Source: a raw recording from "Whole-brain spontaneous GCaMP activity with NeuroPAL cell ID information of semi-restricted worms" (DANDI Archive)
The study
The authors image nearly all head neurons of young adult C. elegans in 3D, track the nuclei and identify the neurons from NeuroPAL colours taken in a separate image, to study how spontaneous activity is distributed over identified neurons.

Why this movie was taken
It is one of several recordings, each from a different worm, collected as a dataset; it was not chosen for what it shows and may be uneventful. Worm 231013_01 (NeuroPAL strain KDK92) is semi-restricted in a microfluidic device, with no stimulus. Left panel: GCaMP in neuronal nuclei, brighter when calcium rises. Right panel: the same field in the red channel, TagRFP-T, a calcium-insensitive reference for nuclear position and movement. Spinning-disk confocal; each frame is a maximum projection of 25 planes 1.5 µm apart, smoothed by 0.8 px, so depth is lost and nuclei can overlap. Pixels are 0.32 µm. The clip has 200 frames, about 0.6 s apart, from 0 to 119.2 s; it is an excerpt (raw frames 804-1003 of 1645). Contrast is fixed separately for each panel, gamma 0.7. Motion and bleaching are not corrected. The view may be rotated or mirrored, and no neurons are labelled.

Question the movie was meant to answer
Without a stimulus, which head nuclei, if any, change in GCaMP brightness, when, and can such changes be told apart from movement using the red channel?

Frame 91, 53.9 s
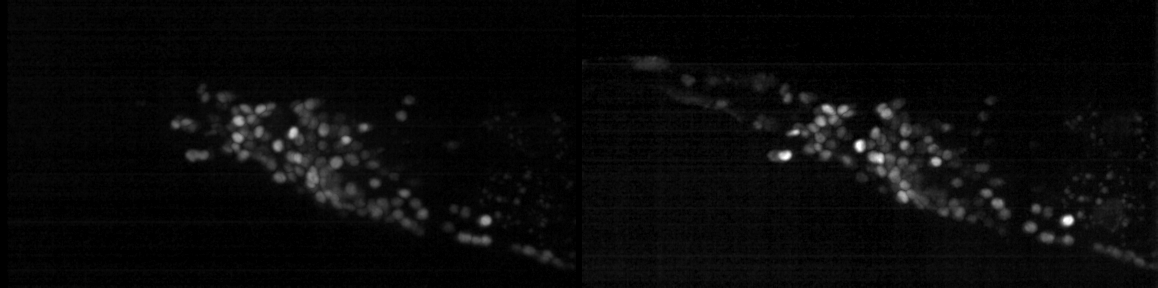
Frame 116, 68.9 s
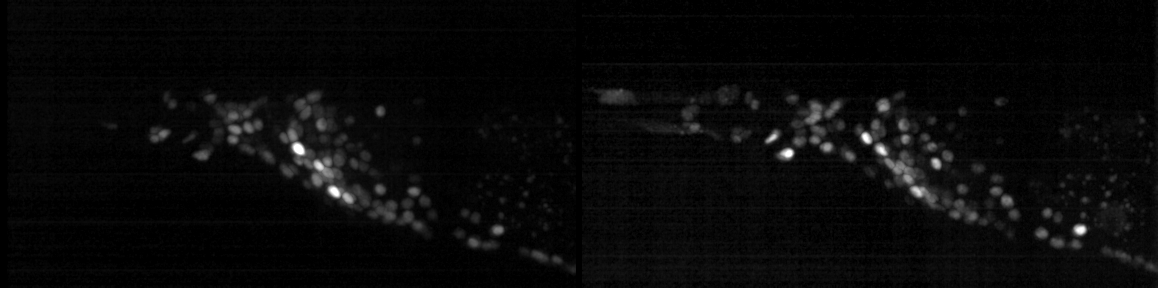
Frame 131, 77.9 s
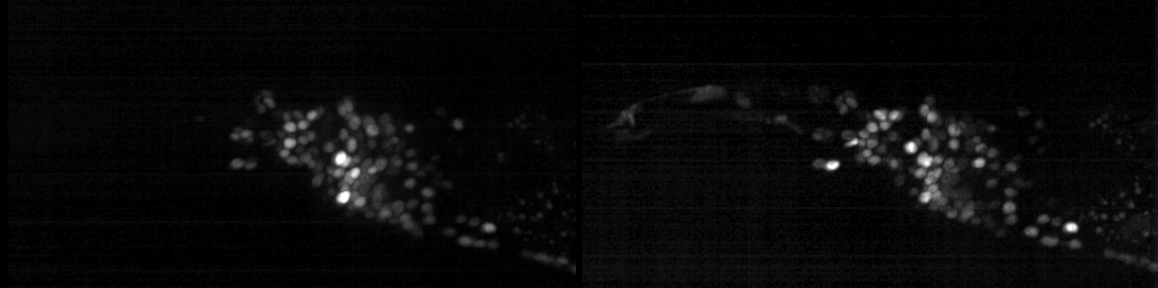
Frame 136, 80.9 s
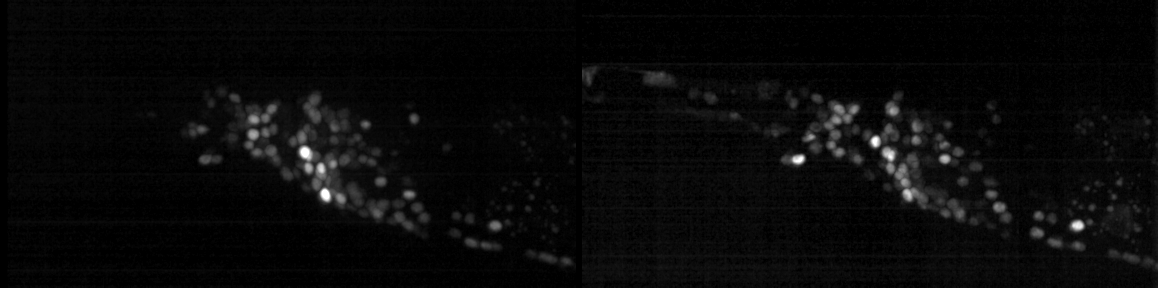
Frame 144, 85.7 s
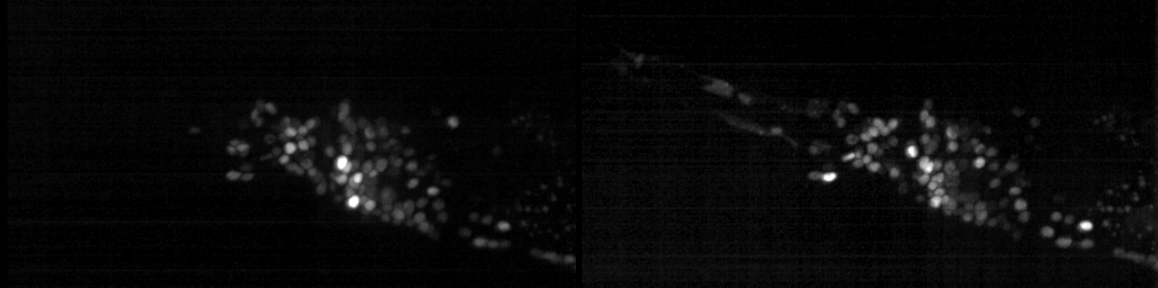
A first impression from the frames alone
Ventral neurons switch on in front-to-back order at different speeds, then stay on past the end of the clip. Seen: the first neuron climbs slowly from about 48-50 s, takes off at 54 s and reaches the display ceiling by 57.5 s. The second starts near 56 s and levels by about 63 s. The third starts near 57 s but is steepest only at 64-68 s. The order of reaching half rise (about 55, 59 and 65 s) matches their front-to-back positions. TagRFP-T at the first and third sites stays within about a quarter of its level. The activity survives many retractions, stretches and nose bends. Known: many C. elegans neurons are graded, and some show plateau or bistable states. Inference: a leader cell may pass a threshold and recruit slower partners, or one shared input may be integrated with different time constants. The slow ramp before the steep rise favours threshold crossing in the first cell.

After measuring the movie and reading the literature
Staggered neuron switch-on is real; order not fixed
In one unstimulated worm, three head neurons switched on one after another over about fifteen seconds and stayed on for the remaining minute, but other neurons dimmed around the same time and only two of three comparable events in other worms ran front to back, so this is probably a change of brain state and not evidence for a leader cell.

What could not be tested comes first: which neurons these are, whether the order recurs in the same worm, and whether any cell causes the others to rise. The clip holds one ignition, has no cell names, and no cell was perturbed.

What is seen is solid. Three nuclei behind the presumed nerve ring go from dim to very bright and remain so to the end. After registering every frame on red, the first ramps from 47 s and takes off at 54.1 s; the second starts near 53 s and is half up at 57 s; the third starts at 57 s and is half up at 65 s. Green-to-red ratios keep the half-rise order and red shifts by only 6-16%. Maximum projection could hide an overlapping nucleus, but the changes centre near the nuclei. Volumes are 0.6 s apart, so a 9 s lag is not a scanning effect, while the 0.3 s between the first cell and an anterior one cannot be ranked. Clipping makes the half-times of the first and third cells too early. Because the clip is an excerpt, the duration is only a lower bound.

The switch is wider than these three. Of 66 nuclei detected, 8 rose and 8 fell with red not lost. Three traced cells were half down by 46-53 s; an anterior nucleus jumped with the first cell; and an earlier, smaller rise in the first cell was not followed by the third. Some measurements favour a leader instead: the first cell's ramp is the earliest of six fitted rises. Others weaken the single-switch reading: one riser drifts up from much earlier, and two of the early-falling cells had also dipped before. The first cell correlates weakly with head position beforehand (r = 0.49).

Other worms test the order. The front cell was first by half-rise in 2 of 3 ignitions; by onset it was clearly first in 1, tied in 1 and last in 1. In a partial re-rise in a fourth worm the second cell led. A fifth was only viewed. Matching by place may pair different neurons, so this narrows the claim to: position does not reliably set the order.

The best reading, inferred, is a switch between opposed network states with cell-specific entry times (about 70%). Such switching and its differences between individuals are in print (PMC6624016), as are sustained anti-correlated activity in restrained worms (PMC13661047) and ordered activation in turns (PMC13246447). What is left is one unidentified example with a ramp. The record reports nothing on order and lists its publication as unpublished. The identities and the full 1,645-frame 3D recording would show whether the ramp precedes every switch.

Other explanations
(1) A leader passes threshold and recruits slower partners: about 15%. For: A's ramp precedes the fitted onsets of F, B, B3, C and D in this event; front cell leads by half-rise in 2 of 3 other ignitions. Against: opposite order in 1 of 3 and a tie by onset in another; F jumps together with A; A's bump at 8-17 s had no C rise; some cells are half down before A's take-off. Untested causally.
(2) One shared input integrated with different time constants: cannot be separated from the best explanation and is counted within it. C starting about 3 s after A's take-off argues for an additional threshold or delay.
(3) Nuclear GCaMP kinetics, expression or display clipping as main cause of the stagger: about 8%. Clipping distorts A and C but C is still far below the ceiling at 60 s, so it does not create the late start.
(4) Motion, depth or overlap in the projection: about 4%. Red is stable, G/R gives the same half-rise order, difference images centre near the nuclei.
(5) A spatial wave from front to back: about 3%. F and the reversed order in rec_16020016 speak against it.

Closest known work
Nearest opened: PMC6624016 (passages), a re-analysis of Kato et al. 2015 immobilised-worm recordings: abrupt coordinated transitions of many neurons, bouts of AVA activity, and neuron activity (e.g. RIML) consistent within but different between animals. Same: coordinated switching with individual differences. Differs: identified neurons and many cycles; passages read do not treat a front-to-back order. Left as new: only this unidentified three-cell example with its ramp.
PMC13661047 (passages): anti-correlated, long-lasting AVA and RME activity in restrained worms, also with buffer only. Same: sustained push-pull. Differs: no onset order in the passages read.
PMC13246447 (passages): defined neurons activate in stereotyped order during turns, with ramps. Differs: navigation with odour, tied to turns.
PMC8439659 and PMC8009680: titles and abstracts only. Kato et al. 2015 not opened.

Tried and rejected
Neighbour bleed as source of the ramp: not supported by difference images. Motion: red and G/R. Repeated frames, panel offset: none. A vs head position: r = 0.49 in frames 1-88, so a partial movement link cannot be dismissed, although the 30 s retraction gave no bump. Unreliable and not used: fixed-threshold times for B2 and E; the half-fall of d7 (46.1 s, which the trace contradicts: it peaks at about 53 s); the solitary dorsal cell (red drops to zero); the fit of rear9 in rec_16020019 with the early window (negative slope). My first version said about 10 nuclei fall; two of the ten were tracking loss, so the count is 8.

